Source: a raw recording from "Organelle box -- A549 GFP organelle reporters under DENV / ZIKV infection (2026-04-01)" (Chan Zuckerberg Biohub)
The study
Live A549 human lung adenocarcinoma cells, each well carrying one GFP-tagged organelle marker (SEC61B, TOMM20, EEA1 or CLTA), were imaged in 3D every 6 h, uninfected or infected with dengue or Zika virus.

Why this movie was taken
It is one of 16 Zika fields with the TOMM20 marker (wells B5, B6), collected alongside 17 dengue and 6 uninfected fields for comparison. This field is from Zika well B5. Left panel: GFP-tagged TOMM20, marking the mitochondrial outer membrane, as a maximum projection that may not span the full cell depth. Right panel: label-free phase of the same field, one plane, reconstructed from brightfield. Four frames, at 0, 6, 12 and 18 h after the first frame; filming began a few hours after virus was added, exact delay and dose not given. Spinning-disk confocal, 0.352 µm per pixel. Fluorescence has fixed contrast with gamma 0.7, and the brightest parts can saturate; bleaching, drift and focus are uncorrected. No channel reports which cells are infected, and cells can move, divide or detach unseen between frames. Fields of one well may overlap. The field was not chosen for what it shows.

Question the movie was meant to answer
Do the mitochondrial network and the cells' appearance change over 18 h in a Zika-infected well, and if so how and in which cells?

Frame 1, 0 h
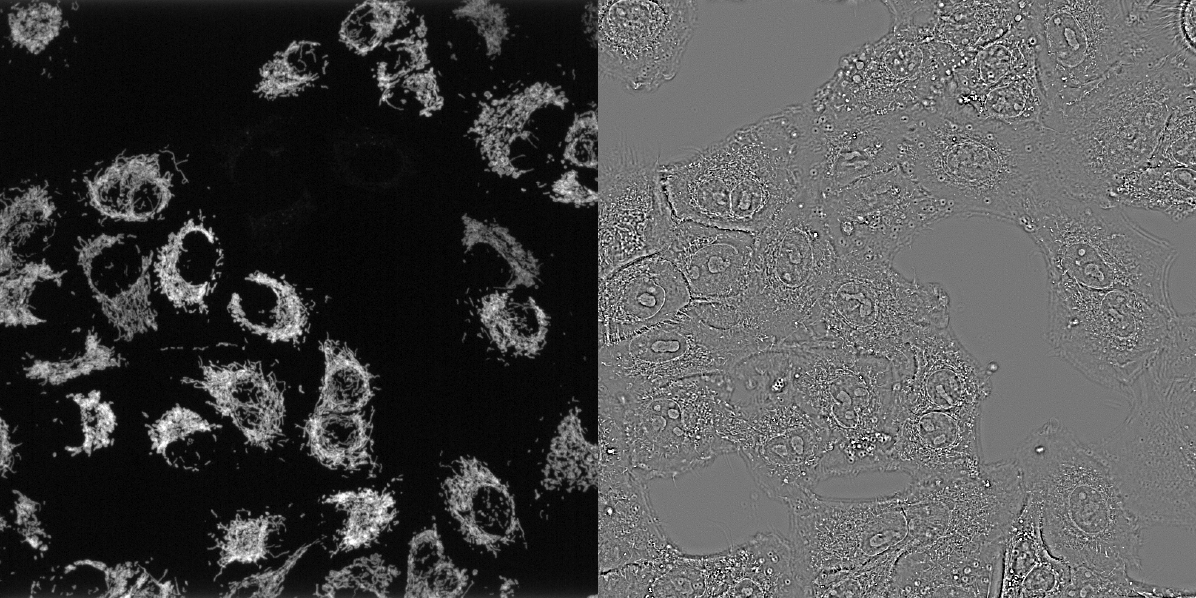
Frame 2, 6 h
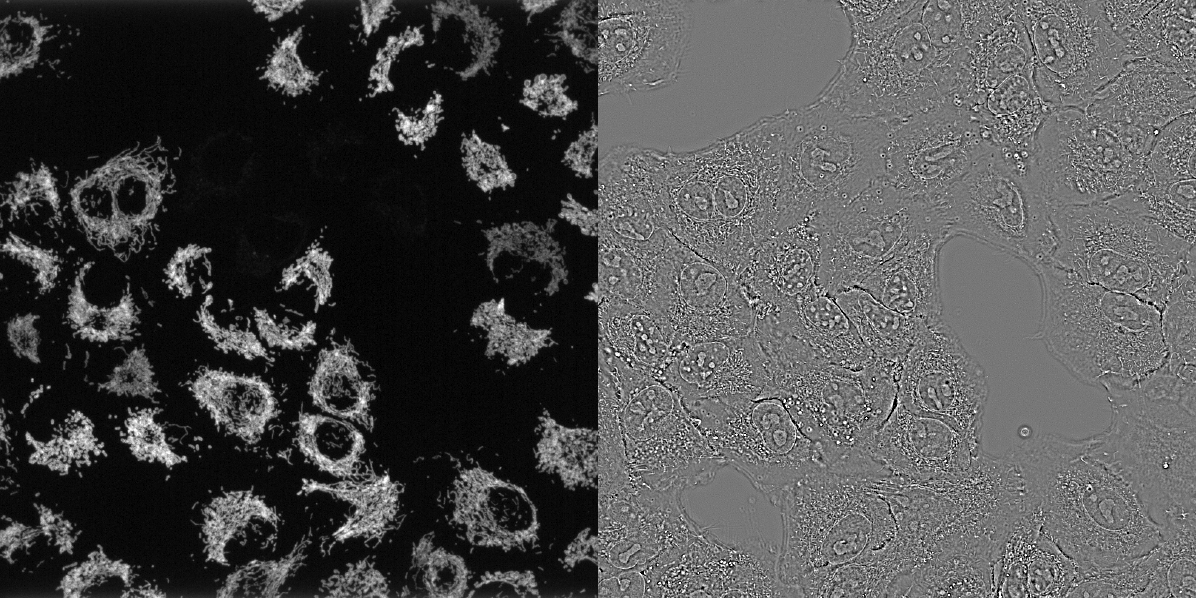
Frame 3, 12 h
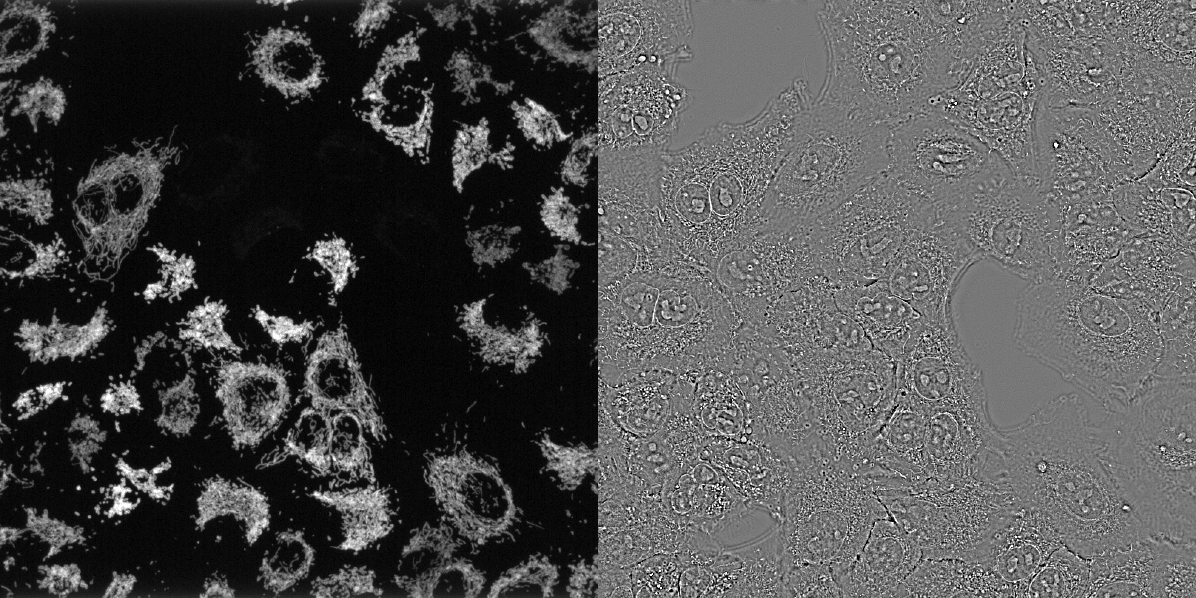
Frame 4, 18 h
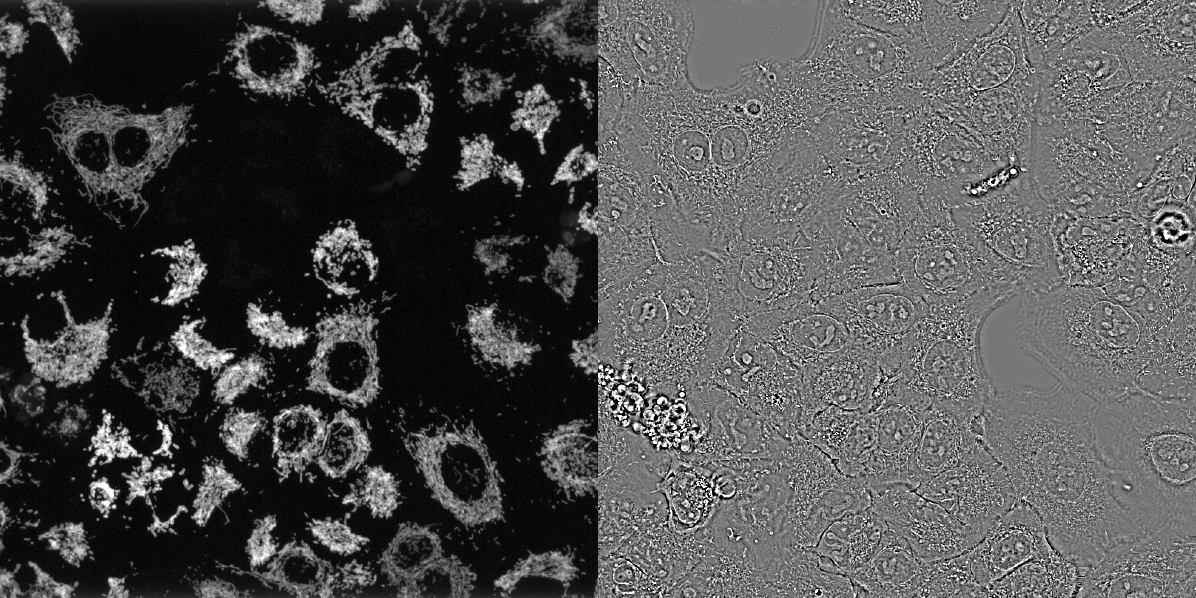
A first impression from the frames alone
Mitochondria stay fragmented and clumped across an apparent division in one local group of cells. Seen: two networks of short, rounded mitochondria at 6 h are followed by smaller, brighter, irregular clusters at 12 h, which are still fragmented at 18 h. Presumed daughters elsewhere show tubules or ordinary crescents. Established: DRP1-driven mitotic fragmentation normally reverses soon after division. Inference: if this is one lineage, a lasting shift was passed to the daughters. Candidates are infection, mitochondrial or DNA damage, or failed fusion. Phase also shows these cells as small and granular, so stress may accompany the change.

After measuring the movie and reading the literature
Clumped mitochondria after likely division, not clearly viral
One group of cells in a Zika-exposed well has bright, clumped mitochondria after a likely but untracked division, and because one pair of cells in an uninfected well looks similar, this one group is not evidence that infection or an inherited defect caused it.

The claim is that one group of cells in a Zika-exposed well kept fragmented, clumped mitochondria through a division, when cells normally rebuild their network soon after mitosis. The tests that would settle cause (infection marker, continuous tracking, nuclear marker, fission/fusion assays) cannot be run here. What follows rests on one group.

Seen. At 6 h two neighbouring A549 cells carry dense, compact networks; at 12 h four smaller, brighter clusters lie in the same area. Summed GFP was 2019 before and 2033 after, halving into 996 and 1036. Only 1% of 810 automatic comparisons matched within 5%, though the clusters were chosen by eye and adding a dim neighbour spoils the match by 14%. Division is likely, not shown. At 18 h the five patches are better read as about three cells. One of two dead-looking bodies lies where a group member had been; the other is nearer a cell outside the group.

Is it a lasting shift? Not clearly. The presumed parents were already bright and compact at 0 h. By a roundness score that separates visibly fragmented from tubular cells, they were ordinary at 6 h (57th-62nd percentile of uninfected cells); the clusters were high at 12 h (92nd-98th) and mixed at 18 h (64th-98th). Brightness and compactness persist more than roundness does, and a maximum projection of small, thick cells may contribute.

Is it special to infection? One pair in one of two uninfected fields looks similar: a single cell (sum 1155) is followed by a compact pair (977) that stays bright and clumped for 12 h, with odd nuclear profiles too. It is also an inferred lineage, and its roundness was ordinary at 12 h, so it matches in clumping more than in fragmentation.

Against my reading, bright compact cells at 12-18 h are commoner in the Zika fields (44 of 316) than in uninfected (13 of 252) or dengue (9 of 143). But 24 of the 44 come from one field that was already high at 0 h, and this movie has 7 of 94. Persistence by the same rule was 21 of 46 Zika intervals, 18 of them in that field, against 5 of 13 uninfected. With one uninfected well and non-independent fields, an infection effect is neither shown nor excluded.

Literature. No paper comes with the record. The nearest paper opened reports clumping inherited by G1 cells lacking Miro or Cenp-F; fission persisting into G1 is known in BLM-deficient cells, and Zika-associated fragmentation in neural and RPE cells.

Verdict: the clusters are real and division is likely, but an inherited abnormal state is not supported. Ordinary variation is the best explanation (about 60%), infection stress the main rival (about 25%).

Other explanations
1. Infection or cytopathic stress (about 25%). For: the excess of bright compact cells in Zika fields above; blobby cells at 18 h 25% and 23% in the other Zika fields against 13.5% and 10.3% uninfected; a dead body on one group position and a rounded group cell; Zika fragments mitochondria in other cell types. Against: no infection reporter; the look is there at 0 h; this field is near uninfected values (12% blobby; 7.4% bright compact); the excess is dominated by one field that had it from the first frame; one uninfected well.
2. Abnormal division or nuclear damage unrelated to virus (about 12%). For: multi-profile nucleus at 12 h in one group cell and in the uninfected pair. Against: one phase plane; overlap or folding can look the same.
3. Inherited fission/fusion defect (about 3%). Against: presumed mothers have ordinary roundness at 6 h, and 18 h cells are mixed.
4. Not one lineage, cells moved in (about 25%, a separate question from cause). For: 6 h gaps, a dim cell also arrived by 12 h. Against: near-conserved GFP total.
5. Imaging artefact. A maximum projection cannot create four separate networks, but it can stack elements in a thick, small or rounded cell and so raise brightness and the look of clumping, and may miss depth; it could account for part of the brightness. Saturation (at most 4.2%) and gamma slightly bias sums. Four frames give no continuity, so excerpting in time limits the lineage claim.

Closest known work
Nearest: PMC4538849 (opened, passages). Cells lacking Miro or Cenp-F keep mitochondria clumped around the nucleus after mitosis, and it says G1 cells 'inherit a spreading defect from previous cell divisions'. Same: clumping persisting after division. Differs: gene loss, no virus, spreading rather than fragmentation. Left as new here: nothing established; only an uncontrolled example in a Zika-exposed well.
PMC7835382 (opened, passages): BLM-deficient cells keep Drp1 active into G1 and have fragmented mitochondria. Differs: genetic model, no lineage followed in the passages read.
PMC8595210 (opened, review passages): mitotic fragmentation normally reverses by the end of cytokinesis; cites Iwata 2020 (not opened) on daughters that retain fission.
PMC7785723 (opened, passages): Zika fragments mitochondria at 24 h in neural stem cells and SNB-19. Differs: fixed time, other cells, no division.
PMC7381349 (opened, abstract and methods): Zika-associated fragmentation in RPE cells, 48 h.
PMC5180086 (not opened, abstract): Zika causes mitosis abnormalities and death in neural progenitors; a lead for rivals 1 and 2.

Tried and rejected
Skeleton segment and component length: failed on visibly fragmented and tubular cells, dropped. Phase registration: implausible shifts, not used. UN2_2 frame 2 is globally dim and was excluded. Segmentation merges the lower 12 h pair and splits one 6 h cell, so only sums were used for the division test. A dead-body detector at 3x median phase texture missed the visible bodies; at a lower threshold it also counted 8 objects at 0 h in ZIKV2_3 and was not validated, so no death rates are claimed. The automatic persistence rule catches only 1 of 7 cell-intervals in this movie because the group moves, so it under-counts such families. My first draft placed both dead bodies on the upper pair; distances show this holds for one only.

